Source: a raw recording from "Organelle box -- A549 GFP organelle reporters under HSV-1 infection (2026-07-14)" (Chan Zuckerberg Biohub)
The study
Live A549 human lung adenocarcinoma cells, each well carrying one GFP-tagged organelle marker, were left uninfected or infected with mCherry-tagged herpes simplex virus 1 (HSV-1) at MOI 3 and imaged on a spinning-disk confocal.

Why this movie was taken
It is one field of an uninfected control well (B3), one of 18 control fields for this marker, to compare with 32 infected fields. Top left: GFP, labelled ATG101 (autophagosome formation sites); the name is doubtful, since the pattern matches EDC4 (P-bodies) on other plates and two lines may have been swapped. Top right: label-free phase, one plane. Bottom left: the virus's mCherry channel, one plane; no virus was added here. Bottom right: Hoechst (DNA), one plane. GFP is a maximum projection that may not span the whole cell depth. 0.351 µm per pixel. Seven frames, at 0, 3, 6, 9, 12, 15 and 18 h after virus was added to the infected wells; cells can move, divide or detach unseen between frames. Contrast is fixed, with gamma 0.7 for fluorescence; the brightest parts can saturate. Bleaching, drift and focus are not corrected.

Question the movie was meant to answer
Without virus, how do the GFP pattern, cell shape, cell number and nuclei look over 18 h, and does any of this change?

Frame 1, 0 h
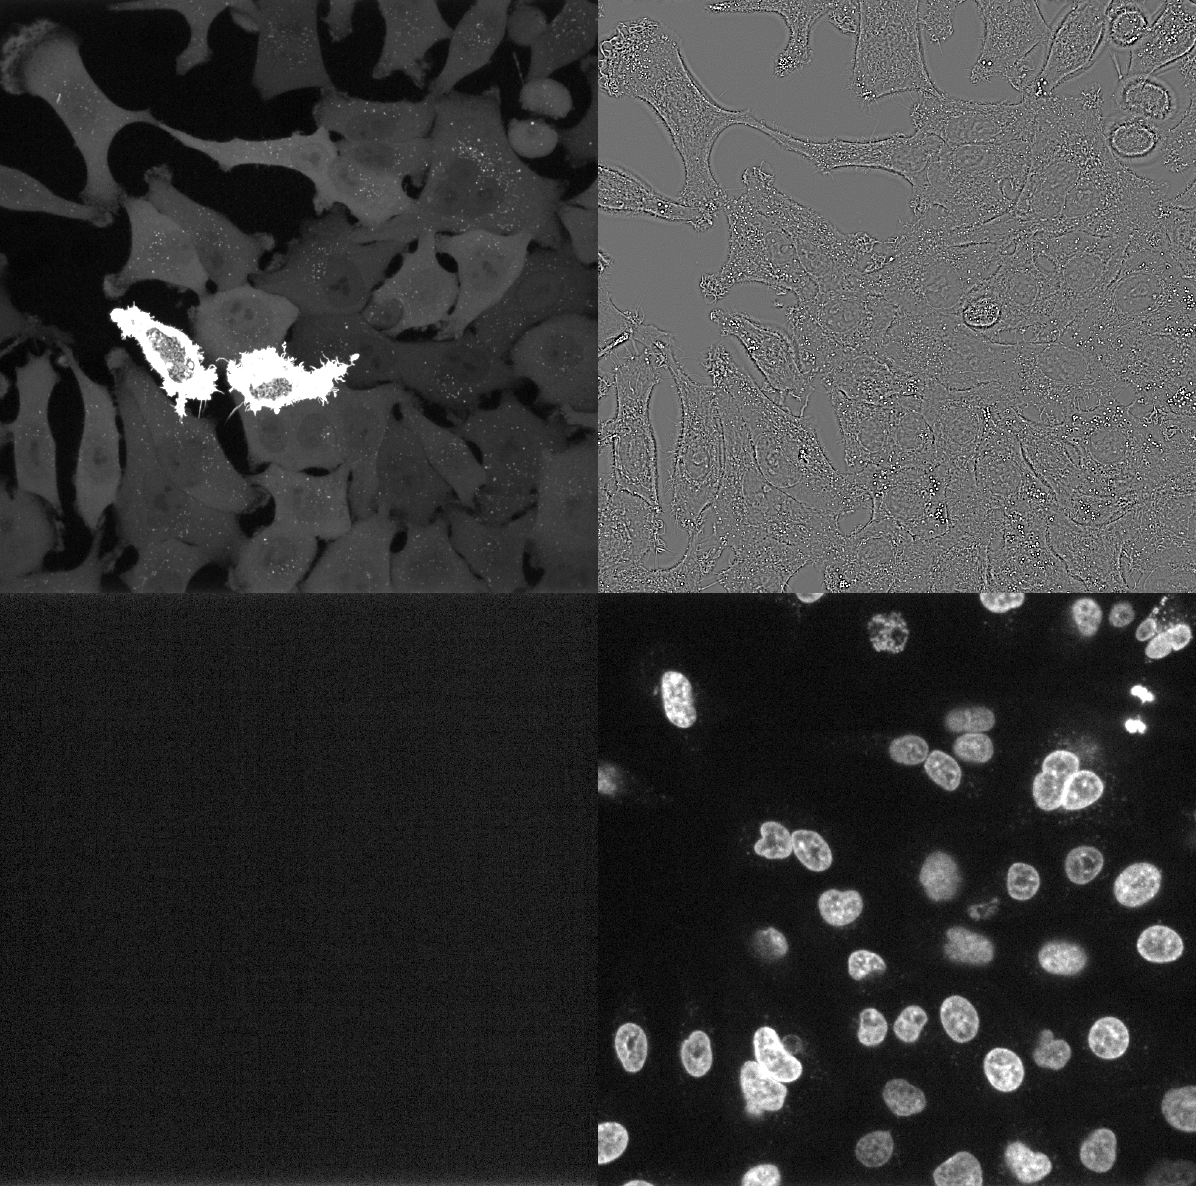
These A549 cells, a lung adenocarcinoma epithelial line, are a healthy, proliferating, patchy sheet. Spread cells pack together, while those bordering the open area, about a fifth of the field, extend broad protrusions and long tails. Interphase nuclei show chromatin texture and dark nucleoli, and many are lobed, as is common in this line. One flat cell has condensed chromatin threads, consistent with prophase. About 90 µm away, two rounded daughters each hold a compact DNA mass, so they are in late mitosis.

The tagged protein is mostly diffuse in cytoplasm and weaker in nuclei, with small puncta in most cells, roughly 29 per 1000 µm² of cell area and densest around a cluster of three touching nuclei that may share one cell. If it is ATG101, a ULK1-complex subunit, puncta would mark autophagosome initiation; if EDC4, they would be P-bodies, where mRNA is decapped. The pattern alone cannot decide. Two spiky cells saturate the signal, probably through extreme expression, so puncta cannot be judged there.

One rounded, granular body, about 13 µm wide, with faint, fragmented DNA is probably a dying cell or an engulfed corpse. A string of bright DNA specks at the upper right border and an out-of-focus DNA haze over the large punctate cell suggest other debris, so some death occurs without virus. The mCherry channel is empty, as expected.

The next 18 h will show how division, crowding, migration and background death alter this baseline, against which HSV-1 effects can be judged.

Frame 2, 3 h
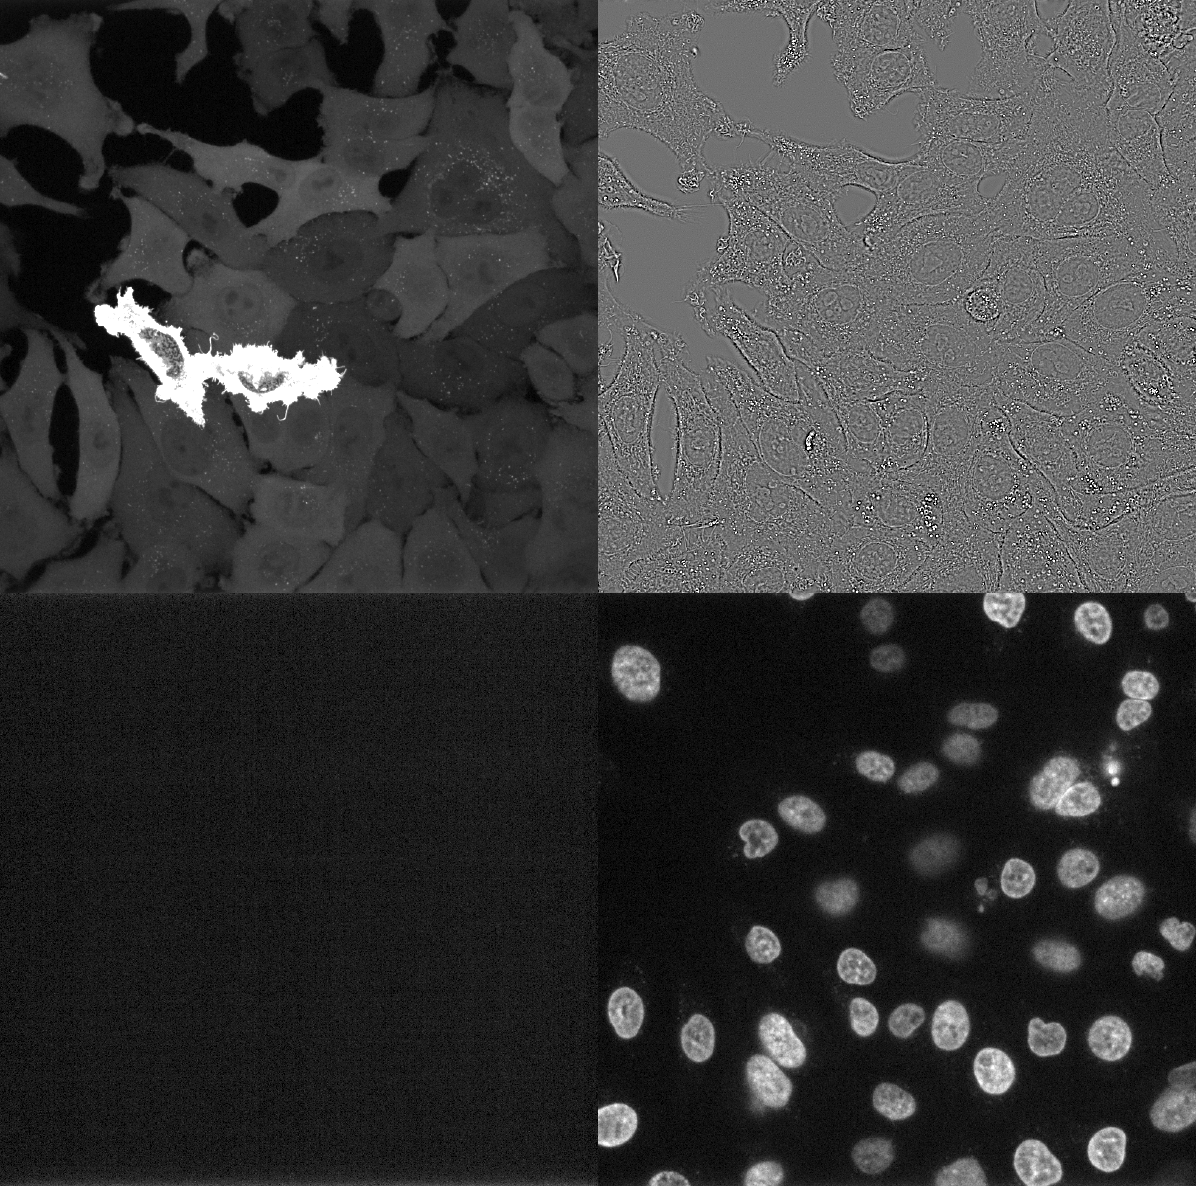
Three divisions finished in these 3 h, which confirms that the sheet is cycling. The prophase cell has given two small, flat neighbours with paired nuclei. The rounded late-mitotic pair has spread again, and its compact DNA has decondensed into textured interphase nuclei. At the right side of the sheet, a broad interphase cell has become two small cells whose irregular nuclei are about half the area of the original, so mitotic entry, spindle work and nuclear reassembly all fitted within one interval.

The cell at the sheet's upper edge has lost its long, narrow shape and spread broadly; its nucleus moved and looks wider, probably because spreading flattens it. The two extreme expressers now touch.

The granular body persists with its DNA in separate clumps, favouring an apoptotic corpse. Condensed DNA fragments are now sharp beside the large punctate cell; a hazy DNA signal on the same side earlier suggests debris that shifted or came into focus rather than a fresh death.

Puncta have fallen to about half their earlier density while the diffuse pool is nearly unchanged, so fading of the fluorophore alone does not explain it. Release of protein from the puncta or a focus change could. They remain densest in the large cell, whose three nuclei are still distinguishable. The mCherry channel remains empty.

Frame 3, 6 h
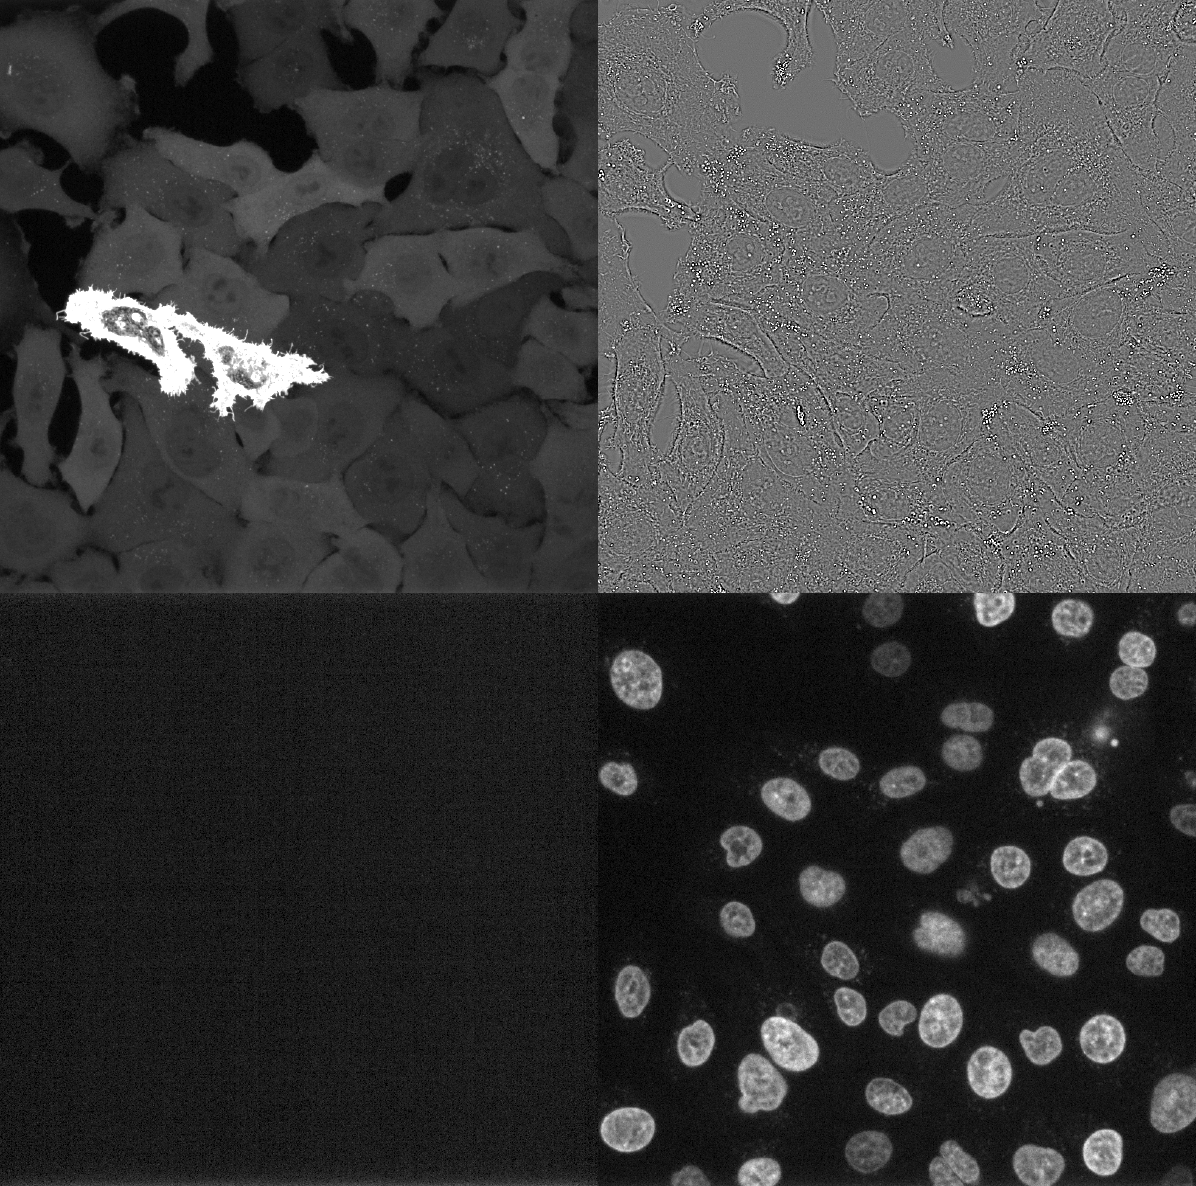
The sheet is closing its gaps mainly by spreading and migration; cell-free area has dropped from about 13% to 8% of the field. The small hole between two upper cells has sealed, and a cell has moved in from the left margin, bringing its nucleus into view and narrowing the open area there. Actin-driven protrusion into free space probably does this. No condensed mitotic chromosomes are visible, but at the lower edge one nucleus has been replaced by two smaller, overlapping profiles in two cells, so a whole division probably passed unseen there.

The two extreme expressers have shifted and reoriented but still touch at one end. Their intact interphase nuclei and spiky, mobile edges show that very high expression has not killed them.

The granular corpse has flattened into an oval and its DNA clumps are fainter, even allowing for a general decline in Hoechst signal, which suits breakdown by neighbours, although focus could contribute. The fragments near the punctate cell persist, more blurred.

Puncta are sparser again, about a third of their density at 0 h, and weaker in the three-nucleus cell too, while the diffuse pool is steady. Less of the marker is therefore visible in foci, though a focus change could add to the loss. The mCherry channel stays empty.

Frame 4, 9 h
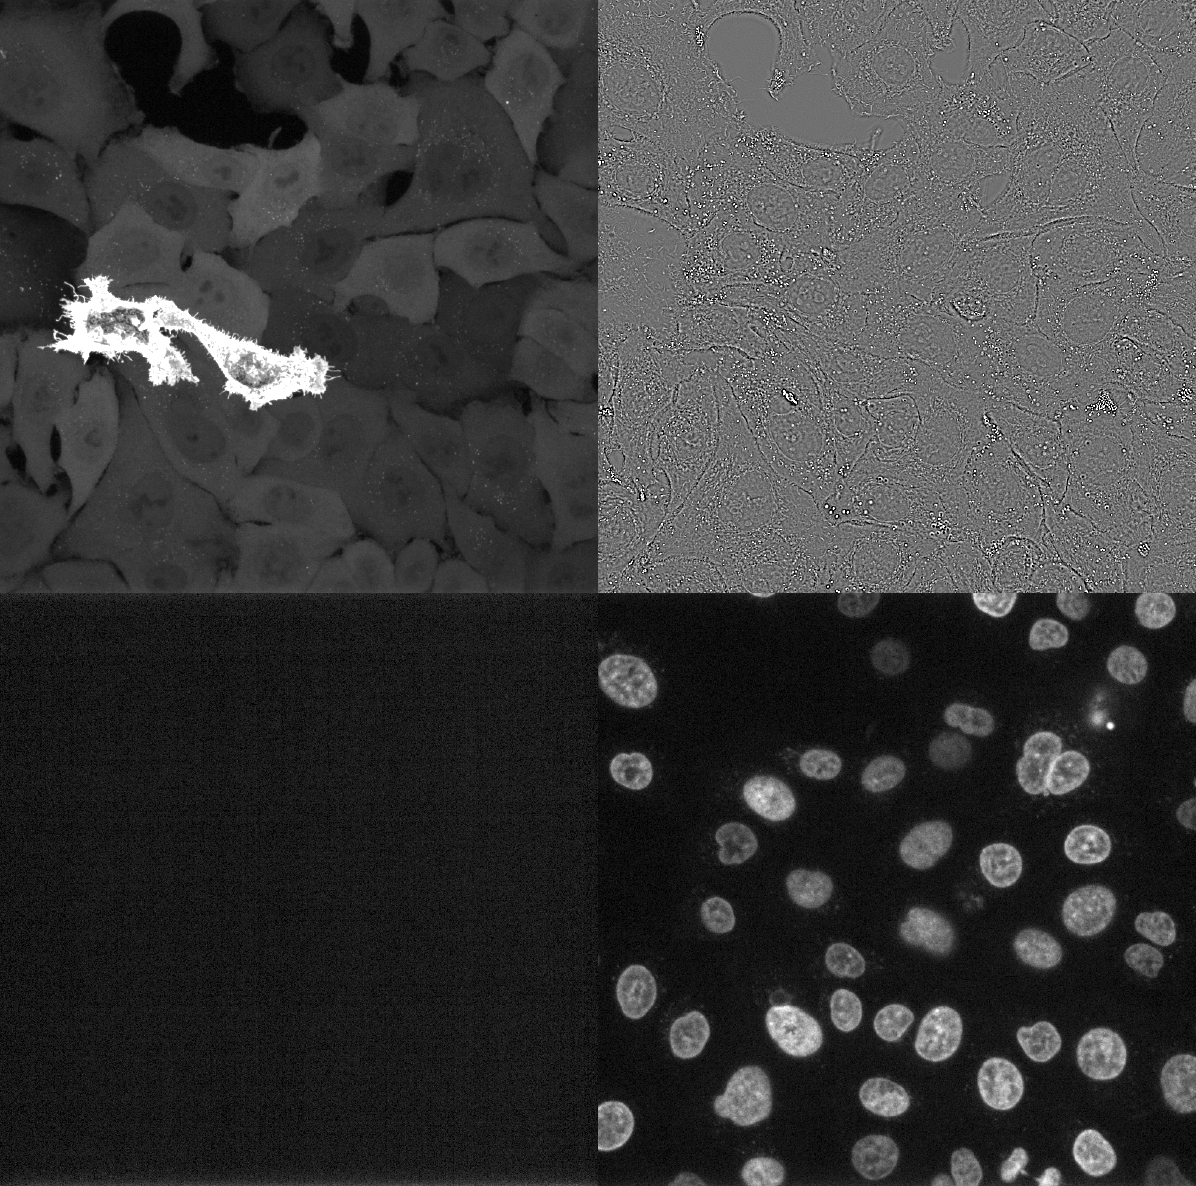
The sheet is still filling its free space, mainly by spreading. A weakly expressing cell at the left margin has pushed a broad, thin lamella across the open area, leaving its nucleus out of view, and the upper gap has narrowed by about a fifth. Actin-driven lamellipodia probably do this.

Division also continues. At the lower edge, one nucleus has apparently been replaced by two small, irregular, compact DNA masses in two rounded cells, which fits telophase or early G1. Each mass carries a short tail pointing at its sister, probably the remains of a chromatin bridge pulled out in anaphase. Near the upper right, a round nucleus has been replaced by a smaller one with another just above it, so a second division probably passed unseen. Beside them, the two sister nuclei from the rounded late-mitotic pair of 0 h have moved apart as the daughters separate.

The extreme expressers remain motile and intact: one is now joined to its partner by a drawn-out neck.

The granular corpse is still a flattened oval outlined against its brighter neighbour, and its DNA is fainter still, consistent with slow degradation.

The three nuclear profiles moved together, favouring one shared cell. Puncta persist but are sparse, and the mCherry channel stays empty.

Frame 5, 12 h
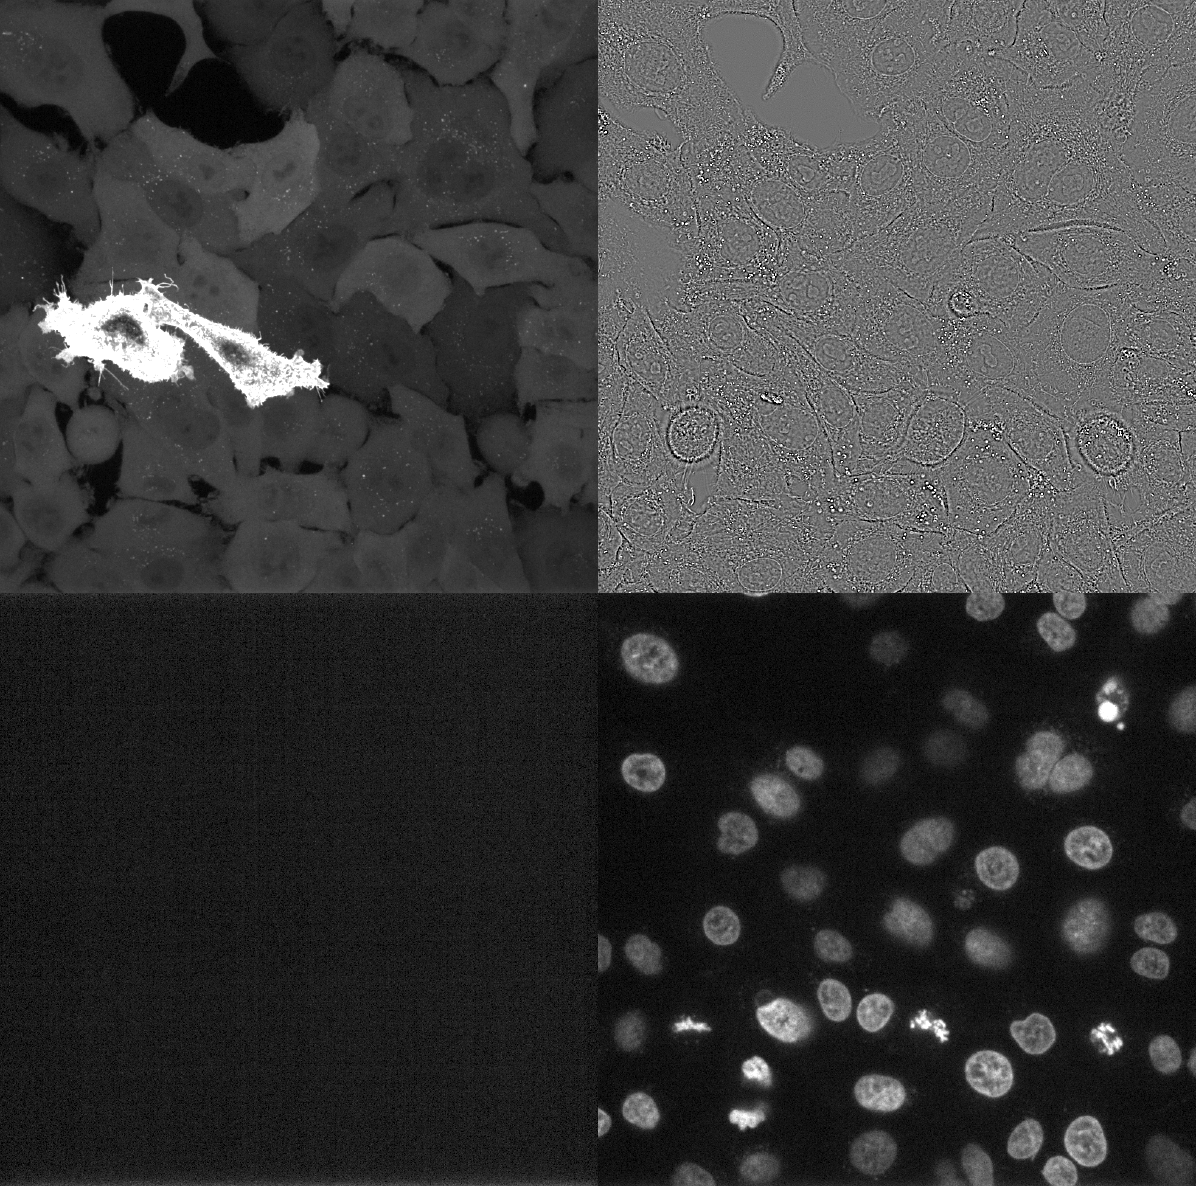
Four cells in the lower half of the sheet are in mitosis together, the clearest burst of division so far. Single interphase nuclei at 9 h have become a metaphase plate seen edge-on, two irregular prometaphase-like chromosome masses, and a separated anaphase or telophase pair derived from the large lobed nucleus. Three hours is enough for this, and four cells could coincide by chance. Near the left and right borders, three large interphase nuclei have been replaced by smaller ones, mostly in pairs, so further divisions probably passed unseen. The compact pair at the lower edge now has smooth oval nuclei, confirming that division.

The metaphase cell and one prometaphase cell have rounded up, probably through cortical actomyosin tension, opening small gaps beside them. Their marker signal is even, with no nuclear shadow, as expected after envelope breakdown. The metaphase cell shows no clear puncta and the rounded prometaphase cell only one. P-bodies do disperse in mitosis in other human cells (PMC3534667), but interphase cells are now so sparsely dotted that only about two puncta would be expected in that area, so this is weak evidence.

Interphase puncta are somewhat more numerous, possibly from focus, since many nuclei are blurred at this plane. For the same reason the saturated DNA ball beside the punctate cell is probably an apoptotic body in focus. The granular corpse has compacted to about 8 µm. A thin process nearly divides the upper gap. The mCherry channel stays empty.

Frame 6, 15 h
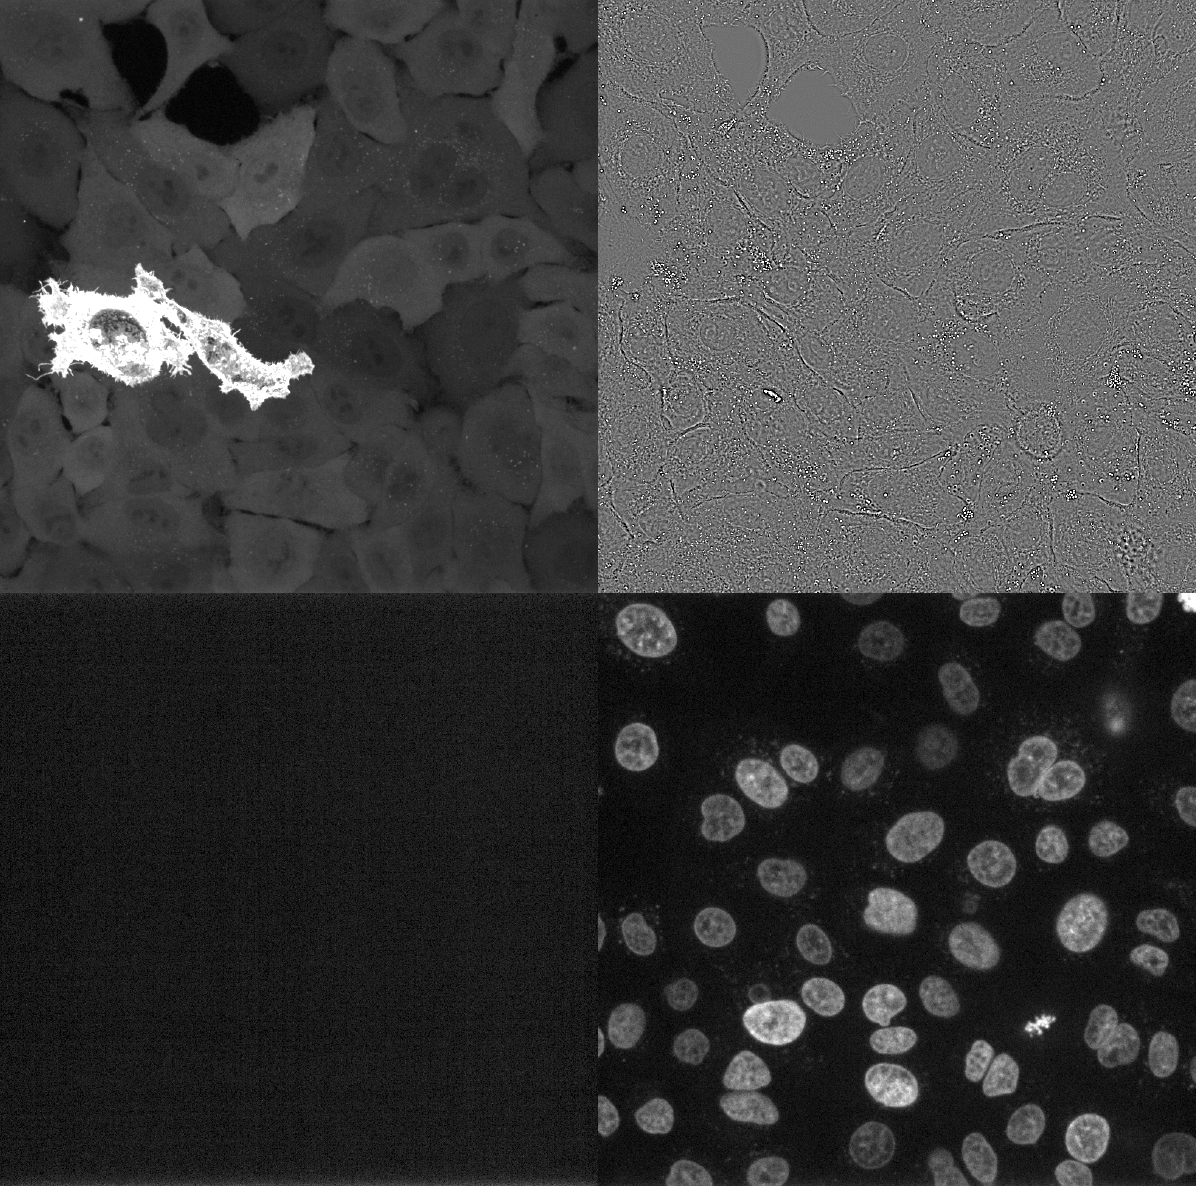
All four mitoses seen at 12 h have now given paired interphase nuclei, so chromosomes separated and nuclear envelopes were rebuilt within 3 h. The metaphase cell has given two small, separate daughters, and the former anaphase or telophase pair now has smooth nuclei pressed side by side. The rounded prometaphase cell, however, has respread around two overlapping, lobed nuclei with no visible border between them, so cytokinesis may have failed there and left a binucleate cell. Two further interphase nuclei, one in the elongated cell below the punctate cell and one near the lower edge, have apparently been replaced by smaller pairs, so whole divisions probably passed unseen. A lobed nucleus between the recent divisions has condensed into a new prometaphase or metaphase figure, and its cell is rounding. A saturated DNA mass at the upper right border may be another mitosis.

The cell behind the thin process has moved in, bringing its nucleus into view and splitting the upper gap into two holes, together about a third smaller than before.

The extreme expressers remain spread, with knobbly edges and intact nuclei. Interphase puncta have halved again while the diffuse pool holds steady, perhaps from focus or turnover. The saturated DNA ball is now a blur, so it may have moved out of plane. The mCherry channel stays empty.

